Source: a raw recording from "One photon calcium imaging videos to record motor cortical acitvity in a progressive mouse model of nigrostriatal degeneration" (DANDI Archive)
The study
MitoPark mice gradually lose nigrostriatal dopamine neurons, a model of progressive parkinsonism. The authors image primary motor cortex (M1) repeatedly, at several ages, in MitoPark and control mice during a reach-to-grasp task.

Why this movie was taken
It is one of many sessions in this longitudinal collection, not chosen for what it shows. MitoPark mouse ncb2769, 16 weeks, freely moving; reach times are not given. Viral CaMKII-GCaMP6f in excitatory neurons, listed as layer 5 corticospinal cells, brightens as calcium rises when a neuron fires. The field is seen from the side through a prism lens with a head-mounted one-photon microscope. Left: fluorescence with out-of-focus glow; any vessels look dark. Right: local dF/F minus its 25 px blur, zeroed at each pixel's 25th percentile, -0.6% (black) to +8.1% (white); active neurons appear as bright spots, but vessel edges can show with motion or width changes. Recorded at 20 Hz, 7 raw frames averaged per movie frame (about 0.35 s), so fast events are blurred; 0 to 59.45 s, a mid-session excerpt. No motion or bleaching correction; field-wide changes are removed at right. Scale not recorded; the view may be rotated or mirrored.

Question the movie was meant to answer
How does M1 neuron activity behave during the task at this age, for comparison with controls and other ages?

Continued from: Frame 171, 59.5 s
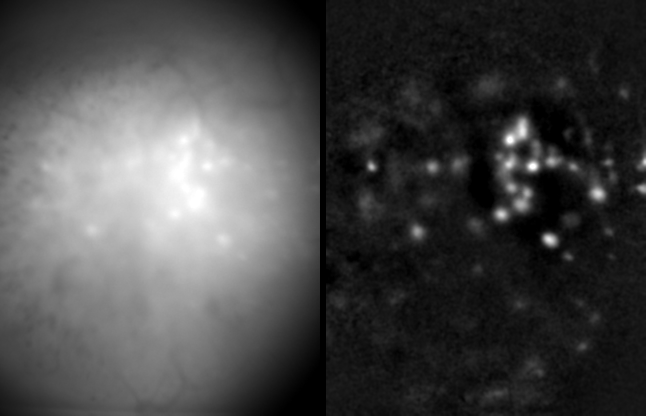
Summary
Excitatory M1 neurons, listed as layer 5 corticospinal cells, admit calcium when they spike. GCaMP6f reports this, so bright somata mark recent firing, probably bursts. Over this minute the population worked as a changing ensemble: a small subset, roughly a tenth of the detectable cells, was active at any time, mostly along a band across the field, and its membership turned over within seconds. The starting set (0.0 s) was largely replaced by 2.8 s. Bouts built over about 1 to 2 s and peaked near 18, 28.7, 52.8 and 58.1 s, with lulls around 10.5, 34.3 and 48.3 s. The last recruited a tightly packed central group still active at 59.5 s. Within bouts, neighbouring cells rose and fell at different times, and a few held high calcium for many seconds. Cell onsets bunch together more than independent timing would give, and the diffuse glow rises with them, so some common thalamic or recurrent drive is likely, combined with cell-specific input; neither was measured. The overlap of the long signals themselves barely exceeds chance. The largest tissue displacement (9.1 to 9.4 s) fell in a quiet period, so movement of the tissue does not explain the bouts.

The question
Partly. The movie shows how M1 activity is organised in one MitoPark mouse at 16 weeks: sparse, rotating ensembles, partly shared bouts (about 18, 28.7, 52.8 and 58.1 s), staggered onsets and offsets, and a few long-active cells. Many neurons still show strong calcium signals, so the imaged network is not silent at this age. It does not show activity in relation to the task, because reach times are missing and bouts cannot be assigned to preparation, reaching, grasping or rest. Nor can it show an effect of dopamine neuron loss or age. One-minute clips from two control mice of the same age are similarly sparse and also hold single neurons active for 10 s or more, so neither feature marks the parkinsonian state. In 6-OHDA mice thalamic excitation of M1 pyramidal tract neurons is weakened (PMC10446482), but one clip cannot test that here. Averaging and display clipping also hide spike rates and fast timing.

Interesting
1. Some neurons kept calcium high for many seconds: one sat at the display ceiling from 2.4 to 14.3 s and flared again at 17.8 s, another stayed near it from 28.3 to 33.6 s. This could be persistent firing or slow calcium clearance. The first cell's second flare fell by about a third within 1.4 s, which favours repeated firing. Simultaneous electrophysiology or voltage imaging, and comparison of decay times with more controls, would separate these.

2. Adjacent cells often handed over activity, as in two neighbours peaking at 35.0 and 37.1 s and the touching central pair (40.9 to 43.4 s), and the last bout packed many active somata together (57.7 to 59.5 s). This could reflect local recurrent excitation or inputs timed separately. I am fairly confident of the staggering, not of any coupling. Source extraction, shuffled-timing tests on whole sessions and single-cell optogenetic stimulation would help.

3. Dark patches later held soma-sized signals (22.4, 39.5 and 52.8 s). Raw fluorescence in the first two stayed near baseline while their surroundings glowed, and the third dimmed mostly together with its surroundings. They are therefore probably quiet neurons made dark by background subtraction, with no sign of inhibition. Motion-corrected raw traces with a vascular label would confirm this.

